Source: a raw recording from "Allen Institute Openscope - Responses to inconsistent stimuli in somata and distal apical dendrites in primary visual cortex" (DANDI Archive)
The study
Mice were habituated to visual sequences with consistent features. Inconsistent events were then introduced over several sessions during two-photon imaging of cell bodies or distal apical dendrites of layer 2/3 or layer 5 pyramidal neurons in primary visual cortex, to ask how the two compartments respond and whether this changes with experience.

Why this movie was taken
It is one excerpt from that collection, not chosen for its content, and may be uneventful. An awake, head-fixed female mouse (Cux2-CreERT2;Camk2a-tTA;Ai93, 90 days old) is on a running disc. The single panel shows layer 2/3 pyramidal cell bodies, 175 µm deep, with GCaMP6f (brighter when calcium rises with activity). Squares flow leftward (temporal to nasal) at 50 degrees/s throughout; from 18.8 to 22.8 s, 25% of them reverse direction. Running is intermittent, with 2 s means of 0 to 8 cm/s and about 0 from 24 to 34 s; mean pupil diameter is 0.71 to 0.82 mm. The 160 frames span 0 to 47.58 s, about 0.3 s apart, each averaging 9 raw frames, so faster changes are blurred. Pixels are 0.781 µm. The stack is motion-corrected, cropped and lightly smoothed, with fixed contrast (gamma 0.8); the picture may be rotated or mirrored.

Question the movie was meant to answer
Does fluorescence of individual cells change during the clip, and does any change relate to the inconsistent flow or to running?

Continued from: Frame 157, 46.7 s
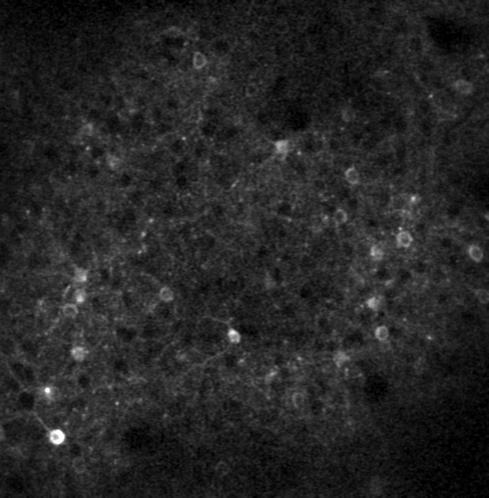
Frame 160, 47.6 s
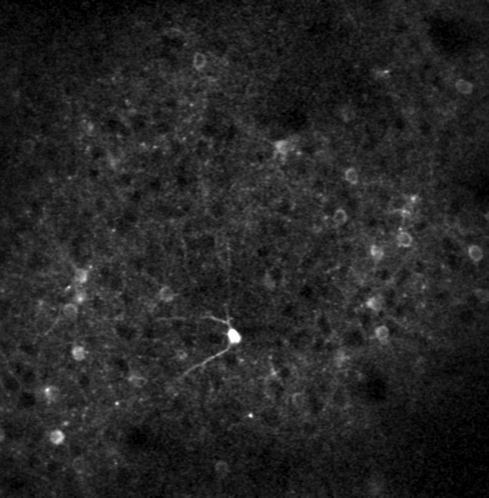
Layer 2/3 ends the clip as it began, with a few neurons bursting in turn under consistent flow. The lowest lower-left neuron peaks at 47.0 s, so bright that clipping hides its dark nucleus, with its process lit. The process is lost by 47.3 s and the soma dims by 47.6 s, as expected once firing stops and calcium is cleared. A right-hand ring cell brightens with a thin process at 47.0 s, then fades.

The below-centre neuron's 46.7 s activity was only a prelude, as at 34.1 s: it dims through 47.3 s, then saturates within one frame. Its two main dendrites and a thin third process light together, probably through backpropagating spikes. Steady rings nearby make drift an unlikely cause.

Individual fluorescence therefore changes clearly and repeatedly. Single cells and small groups burst equally hard without reversal or running. The burst from 19.5 s, however, was the broadest of the clip, and it alone recruited several of its cells strongly and lifted the neuropil across the field. That timing supports a response to the violation, but one trial, with running changing nearby in time, cannot establish it.

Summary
Layer 2/3 pyramidal neurons receive feedforward and feedback excitation while inhibition keeps firing sparse. Spikes admit calcium, which GCaMP6f reports; dim rings with dark nuclei are resting cells. Through most of the movie a few neurons burst repeatedly, mostly on separate schedules, while many rings change little. A lower-left neuron, saturated at 0 s, decays by 3.9 s and refires at 4.8 and 7.2 s; the below-centre neuron bursts near 2.4, 6.0, 7.2 and 8.7 s. Proximal dendrites often light with the soma, probably through backpropagating spikes, and dim first.

The field is nearly quiet at 18.9 to 19.2 s, just after the reversal starts. A field-wide burst follows from 19.5 s and peaks at 20.0 s: lower-left, upper-right, right-margin and spindle-shaped cells flare, and the neuropil brightens by about a sixth in every quadrant. One member refires by 21.2 s, and activity is back to its earlier level by 22.1 s while the reversal continues. A smaller lower-left cluster follows at 24.2 to 24.5 s under restored flow. Strong bursts in single cells occur near standstill at 31.1 s. The below-centre neuron, silent for most of the reversal, fires hard at 34.7, 38.9 and 47.6 s.

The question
The movie answers this partly. Individual fluorescence clearly changes: compare the lower-left neuron at 0.0 and 34.1 s, and the below-centre neuron at 18.6 and 47.6 s. A link to the violation is well supported but not proven. About a third of all strongly changing patches (71 of 204) peak between 0.3 and 2.3 s after the reversal begins, where a uniform spread would give about 9. Several cells, including the filled lower-left cell, the upper-right cell, the compact right-hand structure and the spindle, have their only strong flare then. The response is transient, and the below-centre neuron does not join it. Enhanced layer 2/3 responses to unexpected stimuli are known in mouse visual cortex (PMC9981605). Against certainty, there is one reversal here. In two later sessions of this mouse no such burst follows the reversal; in two clips of another mouse the broadest activity does fall at the reversal, but in one of them it starts to build about 1 s before.

Running is not required for firing, since cells saturate at 31.1 and 32.0 s near standstill. Running raises responses in this area (PMC5030095), and it rises from 2 to 7 cm/s around the burst, so it could contribute; but runs of 8 cm/s at 2 to 4 s and 7 cm/s at 34 to 36 s bring no comparable brightening. I have no frame-by-frame running trace. Unlabelled somata hold their position and contrast, so focus drift does not explain the burst, though small axial shifts cannot be excluded. Clipping limits amplitude comparisons.

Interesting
The burst at 19.5 to 20.3 s joins cells that otherwise rarely fire together and lights the neuropil, yet ends within about 2 s. Feedback or recurrent input may broadcast the change briefly before inhibition or adaptation closes it. Confidence is moderate for the event and low for the cause; averaging many reversals at matched running speed, and silencing feedback, would test this.

The below-centre neuron shows a weaker rise, a dip, then a much stronger burst at 34.1 to 34.7 s and 46.7 to 47.6 s. The first input might prime dendritic excitability, or two inputs may simply arrive in succession. I am confident of the sequence, not the mechanism; unclipped raw-rate traces should show whether it recurs above chance, and dendritic imaging could probe the cause.

Bright spots flash in step with thin processes and no visible soma, as at 22.1 s below centre and at 18.6 s on a lower-left ring. They are probably dendrites of active cells crossing the plane, so one could contaminate a resting ring. Confidence is fairly high, because spot and process rise and fall together across the clip; fast volumetric imaging would trace their somata.

